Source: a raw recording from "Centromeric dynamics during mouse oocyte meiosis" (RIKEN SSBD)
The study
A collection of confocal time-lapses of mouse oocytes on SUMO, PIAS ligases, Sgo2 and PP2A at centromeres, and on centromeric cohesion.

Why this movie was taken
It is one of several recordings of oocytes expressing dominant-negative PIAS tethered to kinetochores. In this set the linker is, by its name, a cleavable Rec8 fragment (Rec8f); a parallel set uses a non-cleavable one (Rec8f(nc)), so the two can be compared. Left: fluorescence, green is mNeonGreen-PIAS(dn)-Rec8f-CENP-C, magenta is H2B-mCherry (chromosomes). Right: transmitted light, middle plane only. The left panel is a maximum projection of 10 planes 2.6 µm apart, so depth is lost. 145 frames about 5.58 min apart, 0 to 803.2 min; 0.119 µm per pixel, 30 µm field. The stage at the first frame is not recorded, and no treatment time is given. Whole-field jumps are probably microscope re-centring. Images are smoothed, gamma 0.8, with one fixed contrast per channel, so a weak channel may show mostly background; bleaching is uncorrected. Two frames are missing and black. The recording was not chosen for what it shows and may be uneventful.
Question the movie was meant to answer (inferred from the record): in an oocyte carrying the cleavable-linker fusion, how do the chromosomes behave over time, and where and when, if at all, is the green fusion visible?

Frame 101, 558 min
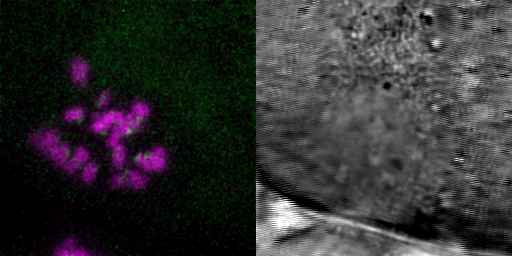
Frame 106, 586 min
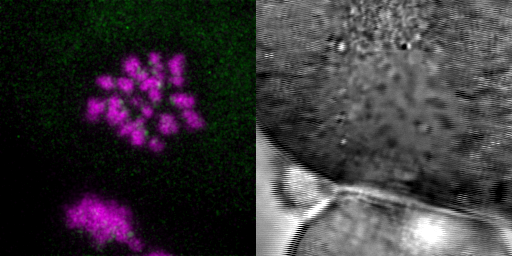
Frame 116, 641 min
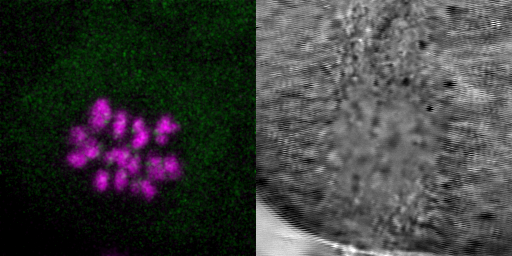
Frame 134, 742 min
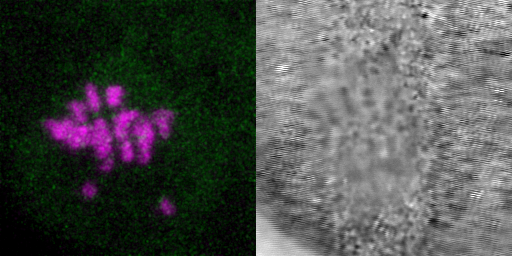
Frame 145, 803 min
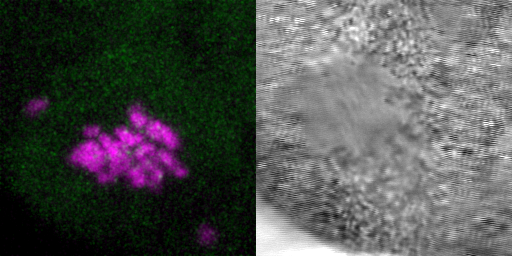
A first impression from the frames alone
Small chromatin bodies repeatedly leave the meiosis II group, first toward the cortex and finally at opposite ends. Frames: from about 658 min one or more small dim bodies lie apart from the group. By 775-803 min bodies sit on both sides, about 25 µm apart at the end, with one near the far edge of the smooth zone at 775 min. The notes measured most at about 0.3-0.6 of an average chromosome's H2B signal. Knowledge: a sister chromatid without its partner cannot biorient and can be drawn to either pole, whereas cohesed pairs align. Inference: some centromeric cohesion has failed after anaphase I although the tethered PIAS(dn) was designed to be released then. Non-cleavable siblings also show strays, so the linker alone does not explain them.

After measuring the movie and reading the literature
Small chromosome pieces stray from egg's meiosis II group
After the first meiotic division, up to three small chromosome pieces, each about half a normal chromosome's brightness, stray from the main group in this mouse egg; two of four comparable eggs clearly show the same, and two are ambiguous.

Two limits come first: no spreads and no fusion-free oocytes are available, so neither centromere number nor cause can be tested here.

In this oocyte the first division looks ordinary: two chromosome groups part at frame 83, the retained set compacts, and it reopens as a meiosis II group. Chromosomes that stand apart at frames 97-101 carry about one dyad's worth of H2B (six bodies, 25.7-32.9k units of a 500k total). From frames 108-111, and frequently from frame 119, smaller bodies appear, up to three at a time, with a median of 0.41 of a dyad's H2B (48 detections of a few bodies). Because the same measurement recognises whole dyads earlier, they are best read as single chromatids. The observation is confirmed, with an earlier start.

The strays rejoin the plate, touch each other, and appear on the cortical side, then the opposite side, then both, ending about 25 um apart. In cleavable sibling L38, with a side-on plate, half-size bodies change visible side seven times in 4.3 hours. If only two exist, at least four crossings occurred, one of about 13 um in six minutes. But this is a projection of a limited depth: bodies hidden by the plate could produce the alternation without crossing.

Clearly half-size strays occur in three of five meiosis II oocytes (main, L38, non-cleavable mut_L9). L52 (median 0.67) and mut_L8 (1.10) are ambiguous or partly dyad-sized, so detachment alone does not prove a lone chromatid. Single centromere foci in mut_L9 (23 of 24 with a focus) do not settle it, because control dyads also showed one focus at most.

The best explanation is loss of centromeric cohesion in one or a few dyads, with unpaired chromatids unable to stay bioriented. The cause is untested. The first reader's inference that the tether's designed release failed is not supported: both linker classes show strays, and young mouse eggs already show some premature separation (8% in PMC5454377).

The biology is largely known. The likely source, Ding et al 2018, concerns this cohesion loss; I could not open it and know it from memory and a citation. Univalents moving from pole to pole are described in PMC8629431, and normal meiosis II chromosomes make 15 um excursions at prometaphase (PMC6680117). What a limited open-access search did not find is lone chromatids changing sides of a meiosis II spindle for hours, seen here cleanly in one oocyte. Deciding tests are spreads with centromere staining, H2B-only controls, and dense 3D tracking.

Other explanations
1. Whole, slow-to-align dyads, about 13% for main. For: normal prometaphase II chromosomes go up to 15 um from the centre (PMC6680117); mut_L8's strays at frames 119-121 are dyad-sized (1.4); the main strays at frames 108-111 fall within a normal prometaphase II. Against: half-size signal, and strays still present about 350 min after anaphase, whereas normal stages from anaphase I to metaphase II add up to about 150 min.
2. Small chromosomes or oblique/end-on views of dyads, about 7%: hard to reconcile with three such bodies at once and persistence over many frames in main; open for L52 and late mut_L8 (0.5-0.8).
3. Broken fragments or non-chromosomal H2B blobs, about 3%: the fairly uniform size is against; untested by spreads.
4. Polar-body chromatin, about 2% in main: that mass is large and separate, and strays emerge from the oocyte's group (frames 118-120). In L38 it did contaminate a check at frames 110-111 and probably 159-161, so only frames 113-157 are used.
Rival to crossing in L38: different bodies on each side alternately hidden by the plate or depth limits; not excluded.
Cause: PIAS(dn) acting before release, residual tether, CENP-C or H2B overexpression, imaging stress, or background. Background is real: 8% premature sister separation and 15% of oocytes misaligned in young mice (PMC5454377). These movies cannot separate the causes.

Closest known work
Nearest opened paper for movement: PMC8629431: mouse oocyte univalents that cannot biorient 'move from pole to pole'; same kind of movement, but univalents in meiosis I, not presumed lone chromatids in meiosis II.
Nearest opened paper for origin: PMC12436617: uncontrolled separase gives many single chromatids by metaphase II; different cause, scored on spreads; cites Ding for SUMO and says sisters without a connection cannot form bipolar, tension-bearing attachments.
Left as possibly new: only live, hours-long side changes of presumed single chromatids in meiosis II, clean in one oocyte (L38) and not proven there.
PMC5454377 (opened): premature sister separation and misalignment in aged mouse MII oocytes, nonzero in young controls; fixed cells.
PMC6680117 (opened): 3D tracks of normal meiosis II chromosomes, excursions to 15 um at prometaphase II, then stable attachment; intact dyads.
PMC12871464 and PMC13192740 (opened): spreads identifying single chromatids in MII eggs.
PMC7617652 (opened): SGO2 and single chromatids in human oocytes; no SUMO result in the returned passages.
Ding et al 2018 (not opened, no PMC id): likely source, same constructs; would treat these strays as readout or residual failure.

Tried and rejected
Centromere counting: green too weak in main (0 of 48 bodies with a focus), L38 (2 of 34) and L52 (5 of 40), and in the six-body dyad control two showed one focus, four none and none two, so the count cannot tell one centromere from two. Direction of the focus in mut_L9: three quarters face the plate (mean -0.62 um, n=24 foci) but few independent bodies; no claim. Cleavable versus non-cleavable frequency: too few oocytes, differing plate tilt, unblinded. L20: track is the polar body. The automatic plate normal is unreliable when the plate is face-on (main before frame 125, much of mut_L9, parts of L52); checks (fixed sign) and 32 (continuous sign) agree for L38 but disagree for L52, so side changes are claimed only for L38, checked by eye. A check detections in L38 outside frames 113-157 were set aside as likely polar-body chromatin.

